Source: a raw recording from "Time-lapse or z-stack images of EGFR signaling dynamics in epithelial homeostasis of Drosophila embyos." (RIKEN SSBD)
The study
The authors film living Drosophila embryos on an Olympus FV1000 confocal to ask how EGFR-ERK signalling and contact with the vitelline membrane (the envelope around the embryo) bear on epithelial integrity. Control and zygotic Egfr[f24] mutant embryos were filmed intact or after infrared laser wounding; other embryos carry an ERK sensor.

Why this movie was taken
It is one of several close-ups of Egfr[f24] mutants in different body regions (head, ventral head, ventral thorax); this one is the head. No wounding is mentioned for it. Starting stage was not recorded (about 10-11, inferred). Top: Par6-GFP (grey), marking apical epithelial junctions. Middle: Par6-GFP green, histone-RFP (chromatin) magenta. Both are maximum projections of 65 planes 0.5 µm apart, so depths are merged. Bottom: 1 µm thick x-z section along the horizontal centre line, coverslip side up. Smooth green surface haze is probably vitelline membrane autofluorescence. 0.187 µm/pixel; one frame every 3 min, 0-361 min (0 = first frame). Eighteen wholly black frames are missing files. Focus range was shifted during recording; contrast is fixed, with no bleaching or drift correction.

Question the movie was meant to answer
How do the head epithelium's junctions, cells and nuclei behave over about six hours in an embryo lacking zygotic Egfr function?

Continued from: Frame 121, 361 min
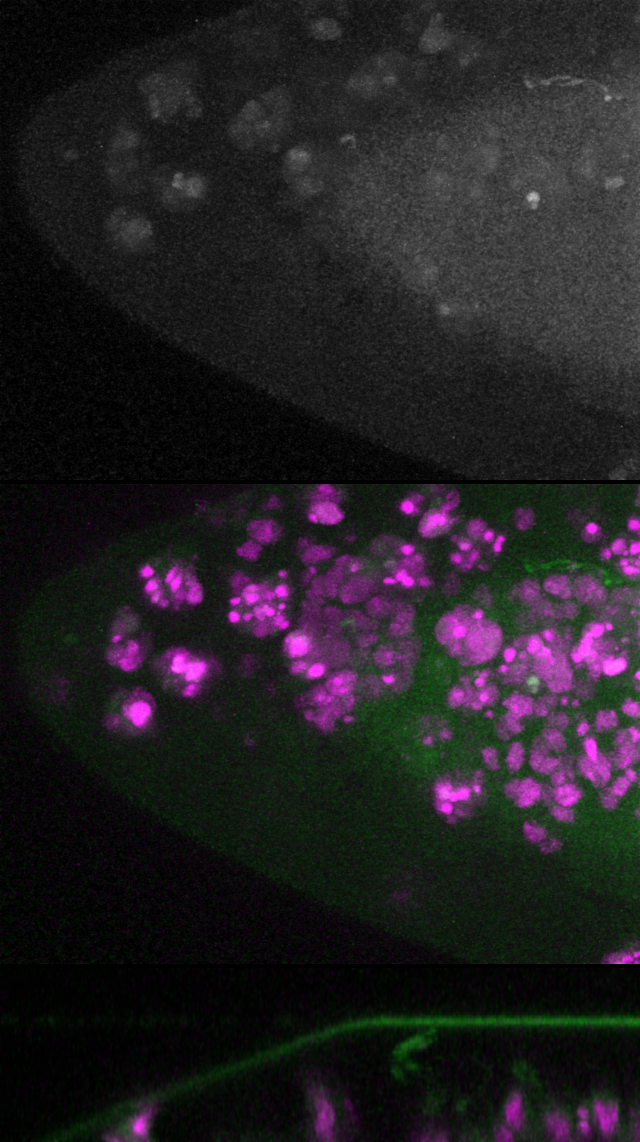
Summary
The embryonic head epidermis is a single-layered sheet whose Par6-marked junctions must hold while cells divide, die and fold. In the embryonic epidermis EGFR-ERK signalling holds down the death gene hid, and cell death is widespread when an amorphic Egfr allele is homozygous (PMC6231689). In this zygotic Egfr mutant, the sheet began with mostly closed Par6 polygons, mitotic cells and upright nuclei beneath the envelope (0 min). Between 12 and 33 min, junctions fragmented at a shallow groove between the two main fields as compact, probably apoptotic nuclei accumulated, one lying above the sheet by 24 min. From 57 to 78 min the anterior field detached and sank about 13 µm below the envelope, its remaining junctions closed, while posterior cells stretched. Posterior strands broke from 90 min, contracted into thick Par6 bars by 132 min and were gone by 150 min. By 202 min, rounded bodies, probably macrophages, held several chromatin balls each. Between 229 and 232 min interior tissue abruptly fell back from the envelope. A small-celled patch stayed closed throughout 111-202 min, and islands formed domes or rings from about 229 min, rolling across the head by 331 min. Displacement and sinking complicate later losses. By 361 min the head was fragmented and corpse-laden bodies remained.

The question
The movie answers this partly. It shows clearly that the head epithelium loses continuity: closed networks at 0 min give way to a gap at 33 min, wider fragmentation at 78-111 min and almost no junctions in view at 150-156 min, with no resealing seen by 361 min. Many nuclei become compact or fragmented, but others stay uncondensed within junction-bearing patches at 202 and 295 min, so the failure is regional. The movie does not establish whether junctions or survival fail first, or that reduced ERK activity is the cause. It has no matched control, death marker or ERK readout, and merged depths, a gradual outward shift of the imaged range and missing frames blur individual fates.

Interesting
Small-celled patches keep closed junctions while neighbouring stretched cells lose theirs (78-111, 202 min). Since hid rises broadly without Egfr in other work (PMC6231689), lower tension, cell identity, or any maternal Egfr product might protect them. The difference is clear, its cause unknown; ERK-sensor imaging and laser cuts of junctions in both regions, with maternal Egfr also removed, would separate these.

Isolated patches become domes and rings, and a late cluster of uncondensed nuclei surrounds a Par6 spot (229-295, 343-361 min). Similar domes form in the ventral-head recording of this mutant, so curling is not peculiar to this field. Fragments may close around their apical faces through actomyosin contraction. I am moderately confident about curling, less about closure; 3D imaging with membrane and myosin markers, plus Rho-kinase inhibition, would test it.

Rounded bodies still hold many chromatin balls at 361 min, after similar bodies appeared at 202 min. Clearance may be overloaded or digestion slow: normal embryonic macrophages are proposed to put uptake before degradation, and some carry extreme loads (PMC7612538). But these may be different bodies or clumped debris, and many drifted. I am fairly unsure; a macrophage reporter with an acidification sensor and single-body tracking would decide.

